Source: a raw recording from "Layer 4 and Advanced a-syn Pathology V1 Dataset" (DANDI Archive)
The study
Alpha-synuclein preformed fibrils, which seed Lewy-like aggregates, were injected into mouse primary visual cortex (V1), and neuronal calcium was later imaged there in living mice. This is Thy1-jRGECO1a mouse 1165, 11 months after injection; the file does not say whether it received fibrils or was a control.

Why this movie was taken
It is one of many recordings collected to follow V1 activity, here at the age used for advanced pathology. The run is labelled DG, read as drifting gratings; stimulus times are not stored. Two-photon imaging shows jRGECO1a, a red calcium indicator in excitatory neurons that brightens when they fire; it does not label aggregates. Left: fluorescence at fixed contrast. Right: same field, rise above each pixel's 30th percentile in this clip, black 0% to white +46%; fine speckle is noise and embossed edges are tissue motion. The clip covers 59.6 s of a longer run (raw frames 207-806 of 1500, 10 per second), four averaged per movie frame (0.4 s), then rigidly aligned and smoothed in time and space, so brief or faint events are blunted. Spatial scale not recorded; the view may be rotated or mirrored.

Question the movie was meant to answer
Which cells or small structures in this field, if any, change in calcium signal during the run, when, and are the changes isolated or shared?

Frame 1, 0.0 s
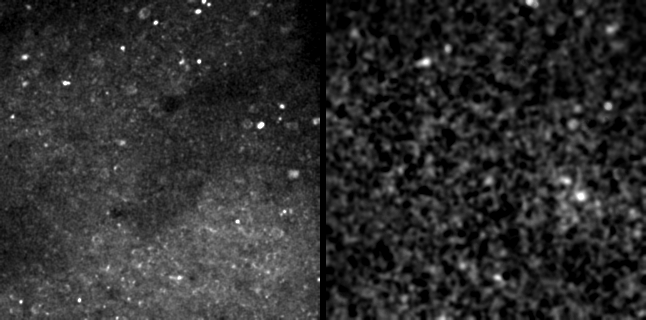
These are excitatory neurons of mouse V1, filmed in the living animal. When a neuron fires, calcium enters through voltage-gated channels and jRGECO1a brightens, then dims over hundreds of milliseconds as calcium is pumped out. In healthy V1, drifting gratings drive differently tuned neurons at different moments; the run asks whether such activity appears here, and whether it is isolated or shared.

A few somata show as faint rings, because the indicator fills the cytoplasm and largely spares the nucleus. The haze between them is neuropil, densely packed dendrites and axons, and the darker bands are probably shadows of overlying vessels. The compact, very bright puncta need not be active: in other work jRGECO1a accumulates in lysosomes, and ageing neurons store autofluorescent lipofuscin. They cannot be read as synuclein aggregates.

At this moment most of the tissue sits near its baseline, with only scattered elevated sites. The strongest is smaller than a soma and matches no bright punctum, so it is probably a calcium-loaded dendrite or axonal swelling; a second small site lies beside it, over slightly raised neuropil. One ring-shaped soma is modestly elevated too. Some other sites coincide with bright puncta, where slight motion could mimic a rise. One frame cannot show whether any signal is rising or decaying.

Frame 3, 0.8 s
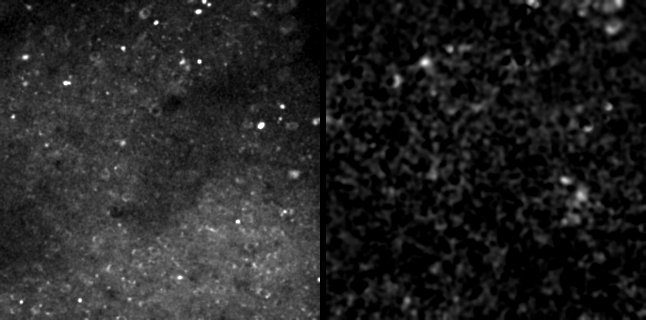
The strongest small site is losing its calcium signal: it stays high for the first 0.4 s, then dims clearly by 0.8 s. That timing fits calcium clearing after a brief burst in a dendrite or axon. Its smaller neighbour fades much less, and a patch of neuropil on its other side stays raised, so the three sites are not locked to one time course. They could be separate processes, or parts of one arbor clearing calcium at different rates.

Across the field, the neuropil calcium signal falls over the same steps, so shared drive to the tissue is probably waning. Other sites diverge. In the dim corner nearest this group, a soma-sized signal broadens and another appears at the border, which may be a neuron beginning to respond. Another sub-somatic site stays raised at the opposite side.

The ring-shaped soma beside the brightest punctum holds its calcium to 0.4 s and has lost about half of it by 0.8 s. The tissue shifts sideways slightly, which leaves a crescent beside a bright punctum, but the puncta stay as bright and sharp as before. Decay after firing therefore explains this loss at least as well as a focus change.

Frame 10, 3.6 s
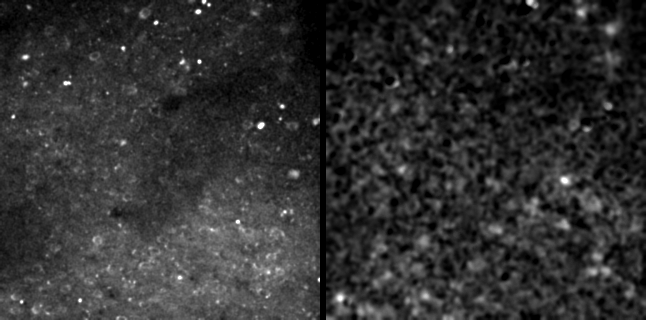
Two neurons give clear transients at nearly the same time. In a pair of adjoining ring-shaped somata, or one soma pressed against a neighbour's process, calcium is faintly up at 1.6 s, strong by 2.0 to 2.4 s, dimming by 2.8 s and nearly gone by 3.6 s. A ring-shaped soma at the field's edge, outside the best-lit tissue, also rises by 1.6 s, is strongest at 2.0 to 2.4 s and brightens in the raw fluorescence, then declines more slowly. Short spike bursts followed by calcium clearance fit both; common input or chance could align them.

Smaller sites keep other schedules: one near the middle of the field stays raised after 2.4 s while its neighbour fades, so they probably belong to different cells or processes.

A shared component also appears. The neuropil is quietest around 1.2 to 1.6 s, brightens from 2.4 s, mostly in the better-lit tissue, and is raised across most of the field by 3.6 s. Summed input to many dendrites and axons could do this, but so could a focus shift.

The 0.8 s group fell quiet, yet its smaller member is bright again at 3.6 s, as are sites in the dim corner. The corner signal was therefore not a sustained response; joint reactivation or a returning focal plane could explain it.

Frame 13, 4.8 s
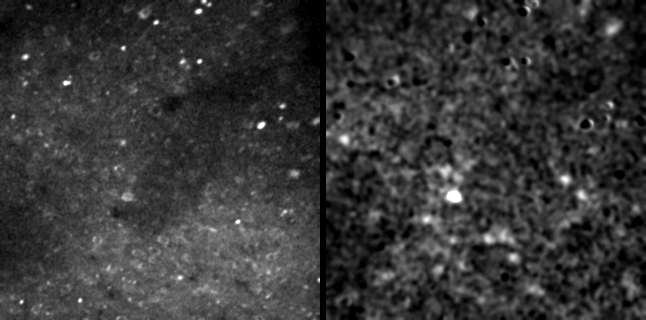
Neuropil calcium climbs across the whole field, reaching its highest level so far from 4.0 s and staying there to 4.8 s, which suggests strong shared input. Within it, a neuron beside the small dark vessel shadow gives a strong somatic signal. It is near baseline at 4.4 s, then its cytoplasm brightens within one 0.4 s step, clearly enough to show in the raw fluorescence. A spike burst, admitting calcium faster than it can be cleared, is the likely cause. However, the bright puncta, whose light should not follow firing, lose about a tenth of their brightness by 4.8 s, so the tissue moved and may have added to this rise. Nearby neuropil and a smaller site also brighten, perhaps its own processes or shared local input.

Other signals keep separate schedules. The brightest sub-somatic site from 3.6 s stays high through 4.4 s and then weakens, while a neighbour peaks about 0.4 s later. An elongated streak, probably a dendrite segment, appears at 4.0 s. In the dim corner, two sites are strong together at 4.0 to 4.4 s, but by 4.8 s one has largely faded while the other persists, arguing against purely joint activity.

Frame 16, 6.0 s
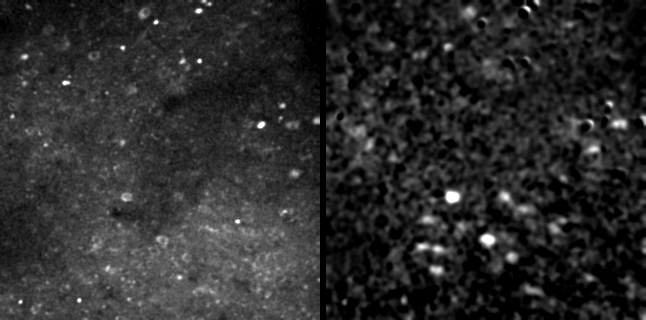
The tissue shows its strongest shared event so far: neuropil calcium peaks at 5.2 s while several neurons are active together. It coincides with a clear displacement, because bright puncta, which should not follow firing, lose nearly a fifth of their brightness at 5.2 to 5.6 s and the rings in view change. An aroused or moving animal could produce both the movement and the activity, but that is a guess.

The neuron beside the vessel shadow peaks at 5.2 s, holds to 5.6 s and has lost nearly half of its rise by 6.0 s, when its dark nucleus is visible again. Its raw fluorescence nearly doubled at the peak while puncta dimmed, so firing for about a second probably contributes, with an unknown share from the changed plane.

A second ring-shaped soma, in the better-lit tissue, rises at 4.8 to 5.2 s, peaks at 5.6 s and is falling by 6.0 s. A smaller neighbouring site starts with it and falls sooner. Short elongated sites, probably dendrites, differ: one peaks near 5.2 s, while a pair strengthens at 5.6 s.

Neuropil falls across the field by 6.0 s while both somata remain clearly raised, so their signals do not simply follow the shared background. The dim-corner site that had persisted also fades.

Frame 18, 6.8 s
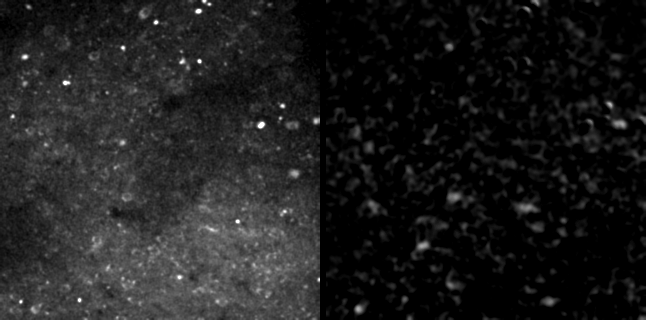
Both active somata are now losing their calcium signal, so this bout of activity is ending. The neuron beside the vessel shadow dims in steps through 6.4 s and is only weakly raised by 6.8 s, while its ring stays visible. That graded fall fits firing followed by calcium clearance. The second ring-shaped soma also falls over successive steps, from its 5.6 s peak to baseline at 6.8 s, when its ring is hard to find. In other Thy1-jRGECO1a mice the indicator loses half its signal in 0.11 to 0.18 s (PMC6181368), so neither fall is too fast for clearance. The bright puncta regain their brightness over the same second, however, so the tissue is also moving back, and each fall probably mixes the two.

Neuropil falls further across the field, reaching a trough at 6.8 s; waning shared input or the returning tissue could do this. Losses are uneven: of the paired elongated sites, one largely fades by 6.4 s while its partner stays raised. The edge soma that was active at 2.0 s begins to brighten again by 6.8 s, against the falling background, so it is probably starting a new burst.

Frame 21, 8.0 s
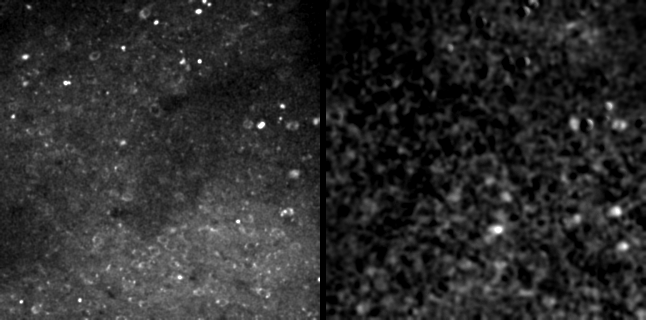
Neuropil calcium recovers from its low at 6.8 s, rising over much of the field by 7.6 s and staying up at 8.0 s. Renewed shared input could do this, but the tissue is still settling after its displacement and many somatic rings in the better-lit tissue sharpen over the same steps, so focus may contribute.

Against that background, one small site in the better-lit tissue climbs steadily, faint at 7.2 s and strongest at 8.0 s. That build-up suggests calcium accumulating in a process or the edge of a soma during repeated firing. Nearer the field's edge, one site rises from 7.6 s, and a soma beside a pair of bright puncta rises at 8.0 s. The ring-shaped soma beside the brightest punctum brightens too, while that punctum and its neighbours keep their brightness, so a calcium rise is the simpler reading; a cell at rest is dim, and its ring should appear when calcium does.

Older signals run down separately: the remaining elongated site peaks at 7.2 s, then fades, and the neuron beside the vessel shadow is only weakly raised. The edge soma outside the best-lit tissue stays bright at 7.2 to 7.6 s and falls by 8.0 s, a second transient like its 2.0 s one.

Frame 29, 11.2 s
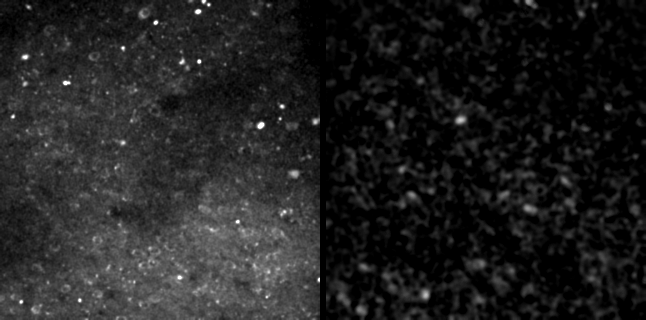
The ring-shaped soma near the field's edge, outside the brightest tissue, produces the cleanest somatic transient so far, its third after 2.0 and 7.2 s. Its calcium is barely raised at 9.2 s, jumps by 9.6 s, is strongest around 10.0 s, then falls through 10.8 s to near baseline at 11.2 s. Its raw fluorescence rises by well over half while nearby puncta and neuropil do not rise with it, so a short spike burst in this one neuron explains it better than a focus change.

The soma beside the paired puncta peaks at 8.4 s and is gone by 9.2 s. The site that had built up by 8.0 s holds through 8.4 s and is also gone by 9.2 s, when the edge of a soma in the ring-shaped cluster lights up and then fades over 0.8 s: successive activity, probably in different cells. Other small sites last about 0.4 to 0.8 s, including one active at 10.8 to 11.2 s.

Neuropil sinks from its 8.0 s level, with no field-wide response. The soma beside the brightest punctum dims as its neighbouring puncta stay bright, which fits calcium decay better than a lost focal plane.

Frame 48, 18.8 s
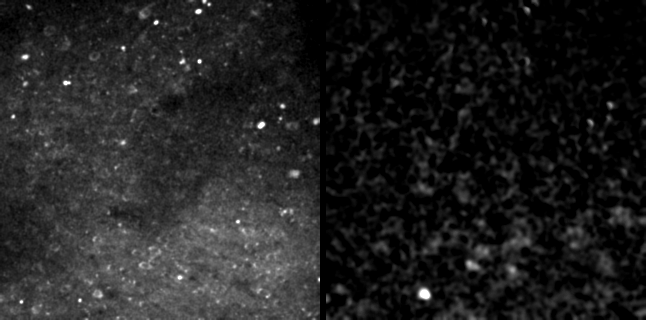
One neuron low in the well-lit tissue, near the field's edge, gives the strongest response of this interval. Modestly raised at 11.2 s and then quiet, it rises at 17.2 to 17.6 s, sags at 18.0 to 18.4 s and jumps higher at 18.8 s. The soma also brightens in the raw fluorescence while its surroundings barely change, so two successive bouts of firing explain it better than focus.

The first bout coincides with a wider one: at 17.2 s a ring-shaped soma in the cluster is strongly raised, with several smaller sites across the well-lit tissue, including one at the edge. Most weaken by 18.4 s. Shared input could align them.

The soma beside the brightest punctum is strong at 12.0 to 12.4 s and weaker at 15.6 to 16.0 s, after its 8.0 s rise, a spacing of about 4 s. Its ring brightens while neighbouring puncta hold steady, so recurring input is more likely than focus. At 16.0 s two compact sites in and near the dim corner rise with it.

The tissue is displaced at 13.2 s, when puncta smear and dim, so changes there are unreliable. Raised neuropil includes the dimmer tissue at 14.0 to 16.0 s but favours the well-lit tissue at 17.2 to 18.8 s; local input or tilt could produce this.

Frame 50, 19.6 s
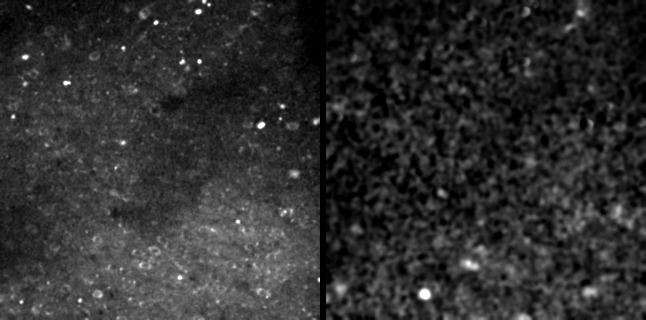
Calcium now rises across most of the neuropil, the broadest shared change since the 8.0 s recovery. It climbs from 18.8 to 19.6 s and reaches the dim tissue as well as the bright tissue. Widespread input to dendrites and axons could produce this; several faint somatic rings become clearer by 19.6 s, which calcium in those cells or a small focus shift would both do.

The strongly active low neuron reaches its peak at 19.2 s and has begun to dim by 19.6 s while the background still climbs. Its calcium therefore follows its own course. Because one short burst should have cleared within a step or two, it probably fired repeatedly from 18.8 s.

In the cluster of ring-shaped somata, a two-lobed signal over the cell that was strong at 17.2 s brightens at 19.2 s and remains high at 19.6 s. Its earlier weakening was therefore not the end of its activity, and this cell probably fired again. The neighbouring spot instead fades by 19.6 s, against the rising background.

Two other somata, one low in the well-lit tissue and one at the opposite edge, brighten at 19.6 s, but their rings sharpen simultaneously, so firing is unproven.

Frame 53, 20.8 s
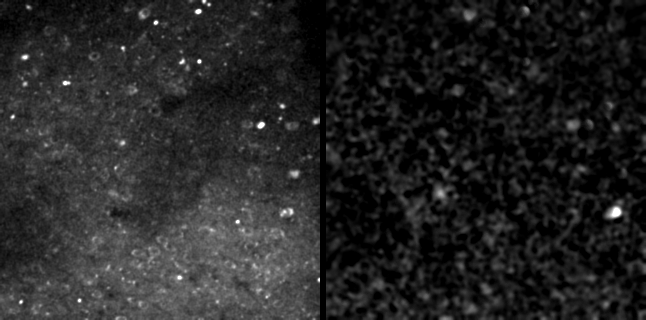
Activity passes from one set of neurons to another. A soma beside a pair of bright puncta, near the field's edge, jumps by 20.0 s, peaks at 20.4 s and is still strong at 20.8 s, even as neuropil calcium falls across the field. It repeats the cell's 8.4 s response more strongly, and repeated firing for about a second probably holds it up.

The low neuron dims in steps from its 19.2 s peak, clearly lower at 20.0 s and near baseline by 20.4 s, with a faint ring still visible. Its bout ends as expected of calcium clearance once firing stops. The two-lobed cluster signal shrinks to one small site by 20.4 s, then disappears.

A small mid-field site beside the vessel shadow peaks around 20.0 to 20.4 s and weakens by 20.8 s, a brief transient. The soma beside the brightest punctum follows a similar course. This is another rise in a series about 4 s apart (8.0, 12.4, 16.0 and now 20.4 s), and its punctum does not change with it, so regularly timed input is more plausible than drifting focus.

The neuropil rise thus lasted about one and a half seconds, consistent with a pulse of shared input, with focus unable to be excluded.

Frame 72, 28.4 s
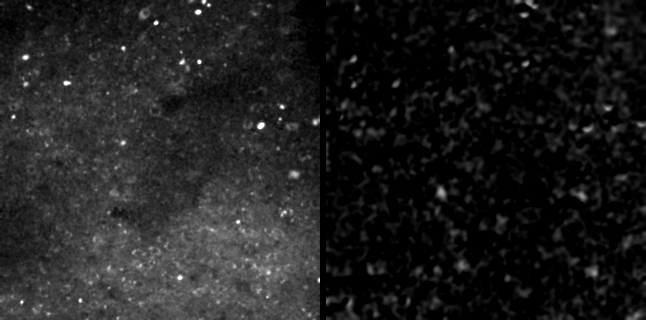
Firing continues as short, scattered bouts that pass between neurons, interrupted by brief shared rises. The soma beside the paired bright puncta has lost its calcium signal by 22.0 s, as neuropil sinks to its lowest level so far. By then a mid-field neuron, visible as a small ring in the raw fluorescence, is strongly raised; it is quiet by 23.2 s, fitting a brief spike burst. One part of the ring-shaped cluster is active at 23.2 to 23.6 s and has faded by 24.8 s.

At 24.0 s neuropil rises for about a second, mostly in the well-lit tissue. A well-lit site, a site in the dim corner and the soma beside the brightest punctum rise with it, the soma about 4 s after its last response, so a shared input is likely. The well-lit site outlasts the background. A nearby one is still raised at 26.0 s, suggesting longer or repeated firing, and two sites in the opposite half of the well-lit tissue join it.

Neuropil rises again from 26.4 to 27.6 s and falls by 28.4 s. Shared input could do this, but dimmed puncta and crescents beside them show that tissue motion contributes.

The mid-field site active around 20 s is raised again at 28.0 to 28.4 s. It overlies a soma-sized patch, so it is probably a neuron rather than a process.

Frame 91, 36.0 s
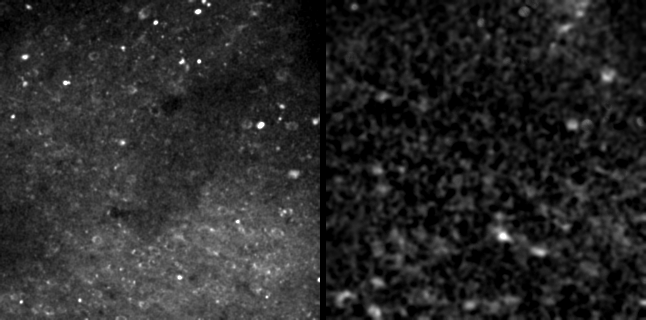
Neurons and processes keep taking turns, each active for about a second or less, until many sites rise together at 36.0 s. At 29.2 s the mid-field neuron of 22.0 s fires again. At 29.6 to 30.0 s one soma of the ring-shaped cluster, the one active at 9.2 s, is strongly raised over quiet neuropil. A brief burst fits best, although puncta dim at that moment, so motion may add a little. Two sites near the field's edge, beside the paired puncta, follow at 30.8 s and are quiet by 32.0 s.

Neuropil calcium then rises in three separate pulses about 2 s apart, at 32.0, 34.0 and 36.0 s, falling between them. Regular shared input could drive this. The soma beside the brightest punctum joins the first and third, 4 s apart.

A ring-shaped soma in the dim tissue begins to rise at 35.2 s and is strongest at 35.6 s, one step before the shared pulse peaks, so it carries its own calcium transient.

Two small sites in the well-lit tissue exceed the background at 36.0 s. One has a dimmer halo and lies where a site was active at 24.4 s; the other is elongated. They are probably active processes, possibly of one neuron. Whether they decay separately from the neuropil will test this.

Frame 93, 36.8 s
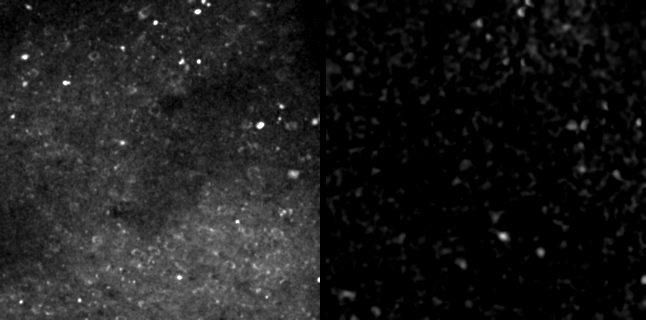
The two small sites in the well-lit tissue outlast the shared rise, passing the test set in the last note: they carry their own calcium signal. Neuropil eases slightly by 36.4 s, then collapses across most of the field by 36.8 s, while both sites stay clearly raised. The stronger one holds through 36.4 s before dimming; its partner shrinks from an elongated streak to a compact spot. This slower loss fits calcium clearing after a burst in two processes. Their overlapping timing allows one parent neuron or shared input, but no connection is visible.

The neuropil collapse takes 0.4 to 0.8 s. In other Thy1-jRGECO1a mice the indicator loses half its signal in 0.11 to 0.18 s (PMC6181368), so the end of a shared input is enough to explain it, and the bright puncta, which would dim if the plane moved, keep their brightness.

The soma in the dim tissue dims in steps through 36.4 s to baseline at 36.8 s, the graded decay expected after firing. The soma beside the brightest punctum holds its signal at 36.4 s and then weakens, like its previous responses. A site at the field's edge brightens over a bright punctum, where motion could mimic calcium.

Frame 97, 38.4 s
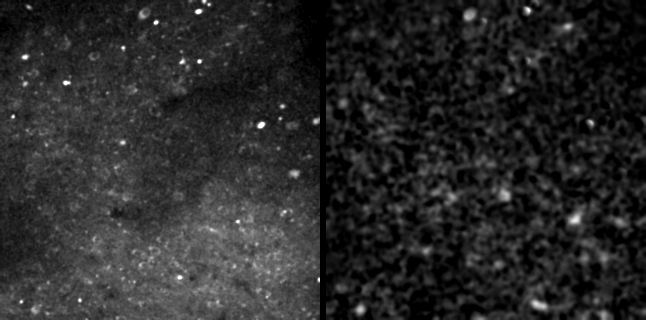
Most of the neuropil passes through another trough and rebound. Its calcium signal is lowest at 37.2 s, recovers slightly at 37.6 s, rises over much of the field by 38.0 s and spreads further into the well-lit tissue by 38.4 s. The raw fluorescence of the whole field swings by about a tenth. The puncta dim only slightly, and after the trough rather than during it, so a lull and return of shared input is the better explanation, with motion adding something at 38.0 s.

The two process-like sites nearly vanish by 37.2 s, ending their bout. Two neighbouring sites in the dim tissue strengthen during the trough, stay raised through 38.0 s and fade by 38.4 s as the neuropil stays up. That opposite course favours local calcium transients.

A site in the well-lit tissue appears at 38.0 s and strengthens, while a mid-field, soma-sized patch holds steady; both could be firing. The edge soma outside the best-lit tissue begins another rise at 38.4 s. A large oval soma at the opposite edge brightens from 38.0 s and clearly by 38.4 s; its ring stays visible, so a calcium rise is plausible, though a small change of plane is not excluded.

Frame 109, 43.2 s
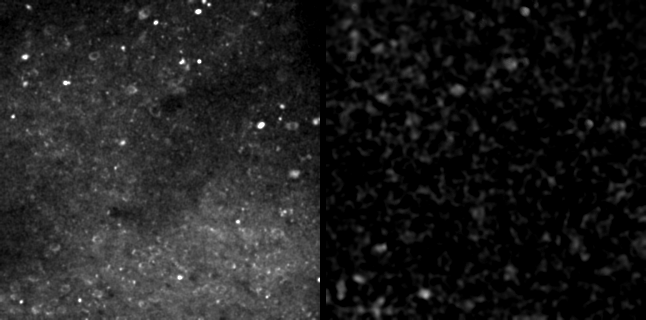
Several neurons answer together around 40.0 s on top of a longer shared rise. Neuropil calcium climbs to a peak near 39.6 s, drops first in the dimmer tissue by 40.8 s and is low across most of the field by 42.4 to 43.2 s. Puncta and rings stay steady through the peak, so waning input is the likelier reason for the fall.

The edge soma outside the best-lit tissue fires again, strongest at 38.8 to 39.2 s and visible in the raw fluorescence. The well-lit site and mid-field patch from 38.4 s are largely gone by 39.2 s, which suggests short bursts. At 40.0 to 40.4 s three mid-field sites, part of the ring-shaped cluster, the soma beside the paired puncta and the soma beside the brightest punctum light up together and fade by about 40.8 s. One of the mid-field sites was active at 20.4 and 28.0 s. With the tissue steady, shared input best aligns them.

The large oval soma stays up from 38.4 to 40.0 s and has dropped by 40.4 s, consistent with a calcium transient of about two seconds.

One well-lit site appears only at 42.4 s, over quiet neuropil, consistent with isolated firing. Two ring-shaped somata are modestly raised at 43.2 s, but their rings are clearer too.

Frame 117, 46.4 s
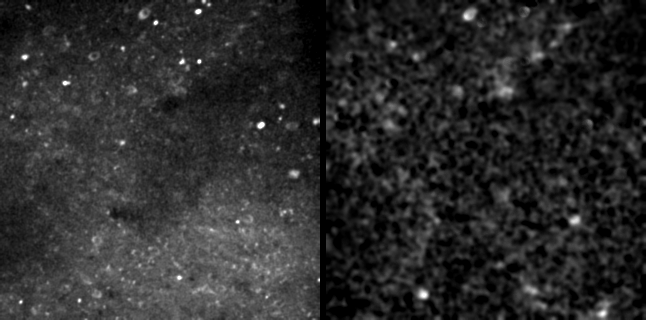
Single neurons again fire in short, separate bouts while neuropil calcium rises and falls around them. At 44.4 s part of the ring-shaped cluster and a small site in the well-lit tissue light up together as neuropil rises, about 4 s after a similar rise in the cluster. Both outlast the neuropil, the cluster cell still faint at 45.2 s, so they probably carry their own clearing transients.

A ring-shaped soma low in the field, the neuron that fired strongly around 19 s, was modestly raised at 43.2 s and quiet by 44.4 s. It returns at 45.2 s over quiet neuropil and stays strong through 46.4 s. That order favours renewed, probably repeated firing over focus.

Neuropil rises again by 46.0 s. The large oval soma and a soma beside a bright punctum strengthen by 46.4 s, but puncta dim slightly then, so focus may contribute. A diagonal streak in the dimmer tissue lasts from 44.4 to 45.2 s, possibly a dendrite. The elongated rise beside the vessel shadow at 46.0 to 46.4 s may instead reflect a shifted shadow.

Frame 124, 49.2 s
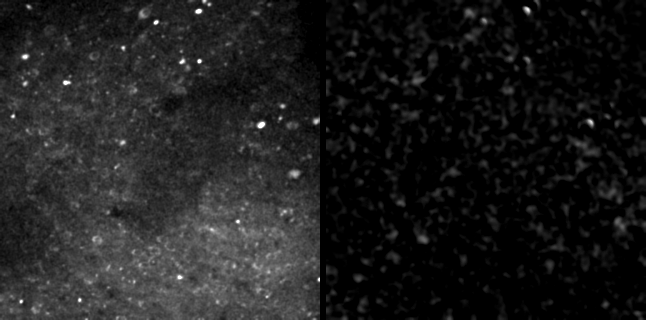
Two neurons, or their processes, in the dim mid-field tissue fire nearly together before the shared signal collapses. Both soma-sized patches are faint at 46.8 s, strong and faintly visible in the raw fluorescence at 47.2 s, and gone by 48.0 s. Similar brief bursts driven by common input would fit, but no connection is visible.

The low ring-shaped soma stays strong through 47.2 s and is quiet by 48.0 s, ending a bout of about two seconds that suggests repeated firing. Calcium then rises in a compact site in the well-lit tissue, peaking near 48.4 s, and in a ring-shaped soma nearer the opposite edge. Both weaken by 48.8 s.

Neuropil is raised at 48.0 to 48.4 s, then falls to a deep, field-wide trough by 49.2 s. Crescents beside bright puncta show that the tissue moved, so waning input cannot be separated from displacement. The large oval soma fades as its ring blurs, leaving its earlier rise ambiguous.

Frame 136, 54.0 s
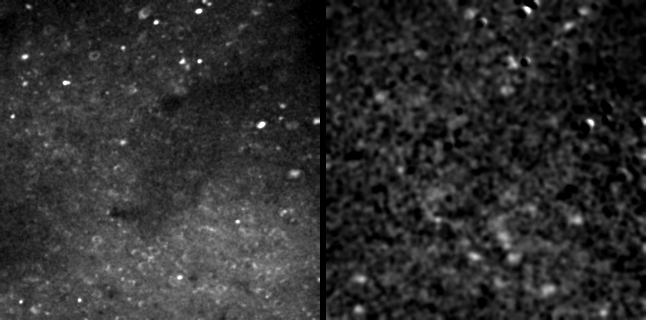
Individual neurons resume firing while neuropil is still low, then several fire together as it rises. A compact site near the puncta in the dimmer tissue is strong at 50.0 s and faint by 50.8 s, fitting a brief burst. A small site in the well-lit tissue peaks at 50.0 s, and another takes over at 50.8 s; both bouts are short. The edge soma outside the best-lit tissue is also raised at 50.4 to 50.8 s.

The clearest event comes near 52.0 s, when a pulse of neuropil calcium crosses the field. Two neighbouring soma-sized sites beside the small vessel shadow are already raised at 51.6 s, peak at 52.0 s, remain strong in the raw fluorescence at 52.4 s and are faint by 53.2 s. The same two rose together at 40.0 s. The soma beside the paired puncta, the soma beside the brightest punctum and part of the ring-shaped cluster join them. All three had also risen at 40.4 s, and the puncta have sharpened again by 52.4 s, so common input is the best explanation.

By 54.0 s neuropil rises broadly, more strongly than at 52.0 s, with several small sites above it. Paired bright and dark edges at puncta reveal tissue motion, so shared input and motion are mixed in this rise.

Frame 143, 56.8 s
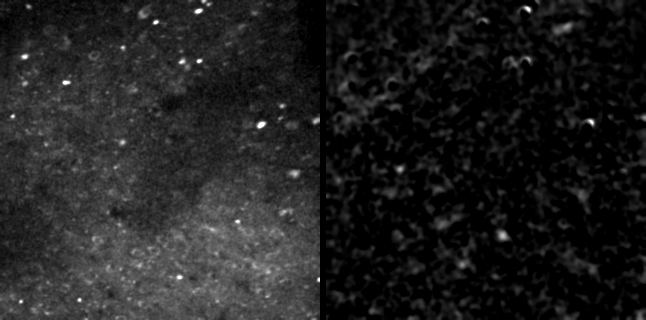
Three neurons or processes give clear, staggered calcium transients around two shared pulses. The strongest is the edge soma in the field's corner, which has fired several times before (10.0, 38.8 and 50.4 s among them). Modestly raised at 54.0 s, it is strong at 54.4 s, peaks at 54.8 s, stays high at 55.2 s and is nearly back to baseline by 56.0 s, visible in the raw fluorescence. It peaks between the neuropil pulses of 54.0 and 56.0 s, so the shared signal does not set its timing; repeated spikes over about a second fit this course. A compact site in the well-lit tissue peaks earlier, near 54.4 s, and fades as a neighbour rises, probably separate cells or processes.

A third site, part of the raised tissue at 54.0 s but then quiet, reactivates strongly at 56.0 to 56.4 s with the second pulse. It lies where a site fired at 24.4 and 36.0 s. It dims but stays visible at 56.8 s as neuropil collapses, consistent with a local burst and clearance. Two dim mid-field sites, the pair that fired at 47.2 s, are raised together at 54.8 to 55.2 s, so recurring common input is possible.

By 56.8 s puncta dim and show crescents, so motion contributes to that fall.

